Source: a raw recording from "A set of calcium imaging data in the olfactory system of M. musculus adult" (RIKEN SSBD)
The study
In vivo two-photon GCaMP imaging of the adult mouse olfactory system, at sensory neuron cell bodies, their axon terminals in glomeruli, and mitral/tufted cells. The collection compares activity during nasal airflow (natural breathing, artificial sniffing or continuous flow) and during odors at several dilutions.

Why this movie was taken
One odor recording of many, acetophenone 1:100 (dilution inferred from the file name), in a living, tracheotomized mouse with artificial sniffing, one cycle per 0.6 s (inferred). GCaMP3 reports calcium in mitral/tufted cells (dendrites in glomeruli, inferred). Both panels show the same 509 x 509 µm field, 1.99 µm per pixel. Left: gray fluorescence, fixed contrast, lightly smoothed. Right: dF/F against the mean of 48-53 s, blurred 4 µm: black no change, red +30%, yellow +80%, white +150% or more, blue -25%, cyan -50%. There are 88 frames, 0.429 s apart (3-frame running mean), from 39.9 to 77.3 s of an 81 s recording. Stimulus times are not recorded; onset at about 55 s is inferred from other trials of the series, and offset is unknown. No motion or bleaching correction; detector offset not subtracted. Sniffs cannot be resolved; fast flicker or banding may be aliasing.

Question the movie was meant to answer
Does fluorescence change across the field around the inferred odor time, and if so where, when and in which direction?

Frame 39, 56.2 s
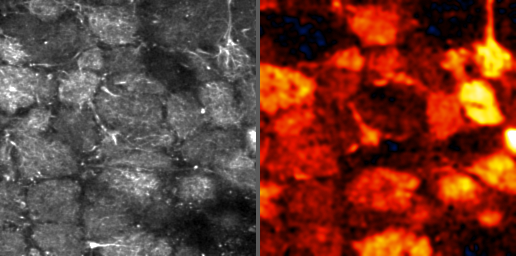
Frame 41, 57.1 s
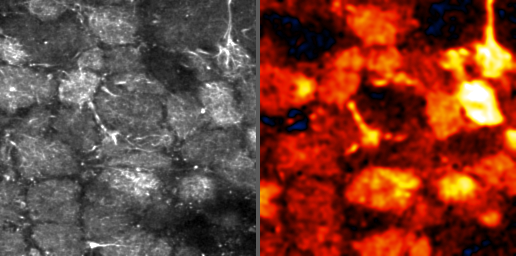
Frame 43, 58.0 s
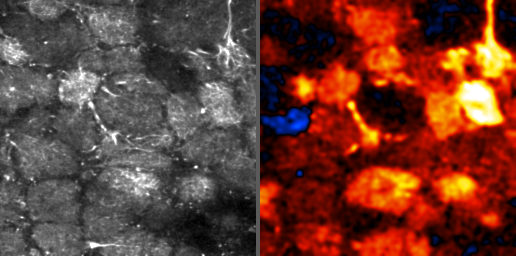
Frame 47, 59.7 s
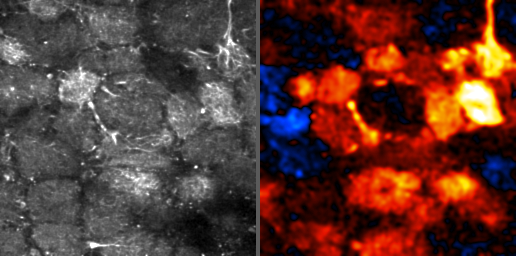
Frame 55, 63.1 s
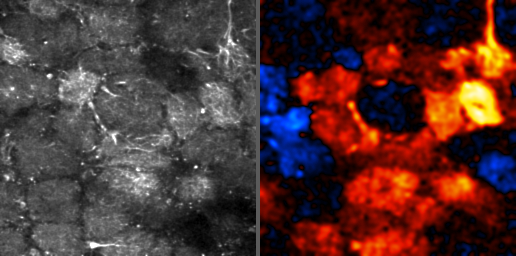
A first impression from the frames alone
The two ends of an apparently single star-shaped cell change in opposite directions at odor end. Seen: branch point and process brighten together from 56.2 s beside central tufts that stay near rest. From 67.8 to 69.6 s the branch point falls below reference, while the far end of the process rises to about +35-40% and then fades. The branch point stays about 20-25% low to the end. My notes say another trial of this field repeats this. Inference: either one cell has compartments with separate inputs (tuft versus soma or dendrite), or a second cell with an off-response lies at the far end. Independent calcium within one juxtaglomerular or tufted cell would be the more unusual result.

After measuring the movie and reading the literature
Neighbouring spots part ways when the odor stops
In both recordings of one mouse, a small bright spot at the end of a nerve-cell process briefly brightens again at about the time the odor seems to stop, while the rest of the process falls below its resting level; whether spot and process are one cell or two cannot be told.

Not tested: whether the spot and the process are one cell. That needs a z-stack or single-cell fill, and none exists. What follows rests on one spot in one mouse, seen in 2 of 2 trials.

During the odor, a star-shaped branch point, the beaded process running up and left from it, and a bright swelling at its far end all light up, and in still frames they look like one cell. At about 67.5 s, the apparent odor end (stimulus times are not recorded), they separate. The process and branch point collapse and stay about 40% below their pre-odor level to the end. The swelling, which had been fading, brightens again from +58% to +99% within a second and is near rest two seconds later; in the second trial it goes from 59% to 92%. These rises are about seven to eleven times the spread of the spot's resting fluctuations. The fall of the process holds with an earlier baseline.

The first reader was right about the event but the swelling is not a pure off-responder: it is strongly excited during odor, starts 0.2-0.6 s after the branch point, and then rebounds. The three-frame averaging blurs timing but cannot make a rise. Lateral movement is at most 0.05 pixel, and the surroundings darken while the swelling brightens. One check is less clean: among 78-79 quiet puncta, 13-14 change by more than 20% at odor end, against 4-8 in control windows, although the median changes by only 1-2%. Slight axial movement is therefore possible, though unlikely to give the same paired event twice.

Two cells remain the better reading, at about 62%, but less firmly than it first looked. In favour: the swelling is 9-10 um across against 6.5 um for the beads of the process, and differs in time at both onset and offset. Neutral: its length and the dim gap beside it match those of the beads. Against: it lies in line with the process, a weak spot-like component appears at the first bead, and the overall correlation with the branch is 0.89. A field-wide map was uninformative in single trials, and in both trials together yielded only this spot and a slow tail at the image edge; a supposed second example at (50,76) did not pass.

Small neurons with offset or rebound responses at glomerular borders are known (PMC3578271), and some mitral/tufted cells signal concentration decrements (PMC6397952). What would be new, opposite calcium in two parts of one neuron, stays at about one in five. The cell type is open, since mitral/tufted labelling is itself inferred. The source paper was not opened, so its Figure S4 is unchecked.

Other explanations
1. One neuron with separate calcium in a soma-like end and in its dendrite, about 27%. For: in line, looks continuous, spot-like component at the first bead. Against: spot wider than the process, delayed onset. Slow somatic calcium could give a lag or slow decay but not by itself a 0.34-0.41 dF/F new rise while the dendrite falls below rest. Not testable in one plane.
2. Axial movement or focus change at odor end, about 7%. For: no motion correction; 13-14 of 78-79 quiet puncta change >20% at offset versus 4-8 in controls. Against: median change only -1 to -2%, no lateral shift, same event in 2 of 2 trials, return to rest within about 2 s while the process stays low.
3. Neuropil contamination or display, about 3%. Against: present in gray fluorescence; ring falls from 0.302 to 0.246 while the spot rises.
4. Clipping, averaging or baseline choice, about 1%. A 3-frame running mean smears timing and lowers peaks but cannot create a rise; the fall survives another baseline.

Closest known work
PMC3578271 (opened, passages): nearest. Juxtaglomerular neurons in vivo include OFF cells (3% of responders) and odor-inhibited cells with rebound firing after offset in 4 of 7; about 80% of responding cells lie within 20 um of the glomerular border. Same: offset rise in a small round object at a glomerular edge. Differs: bulk dye, cell bodies; the passages read describe no ON cell with a rebound and no spot joined to a process that falls. What is left as new: only that pairing, in one example.
PMC6397952 (opened, passages): some mitral/tufted cells signal concentration increments or decrements. Differs: spikes, awake, no spatial detail.
PMC8059884 (opened, passages): diverse glutamate and mitral/tufted calcium dynamics, including suppression. Differs: no within-cell contrast in the passages read.
PMC4219419 (opened, passages): fast on/off tufted cells; no offset rebound in the passages.
PMC3610170 (opened, passages): apparent offset responses follow sniff bursts in awake mice; sniffing here is artificial (inferred).
Abstracts only: PMC6597857, PMC5890244, PMC6397951. No paper returned shows opposite-sign calcium within one such cell at offset; a search of openly licensed abstracts is not proof of absence.

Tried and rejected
Lateral shift, duplicated frames, clipping, ring subtraction, alternative baseline: none explains the event.
Short-window noise correlation, spot versus process: signs inconsistent (-0.68 to +0.53), and within-process pairs also varied (-0.75 to +0.75); not used.
Dim gap and spot length as evidence for two cells: dropped, because process beads show the same.
Whole-field rebound map: in each single trial the rebound pixels (291 and 197) are FEWER than the same loose statistic gives in baseline windows (1,686-2,948 and 1,461-2,053), so a one-trial map means nothing. Requiring both trials leaves 43 pixels, with two clusters of 6 or more: this spot (14 px) and (244,81) near the image edge (7 px), part of a slow tail. The spot at (50,76) did not pass; by ROI it rises 40% -> 53% in main (modest) and 34% -> 57% in the second trial. It is therefore not counted as a second case.

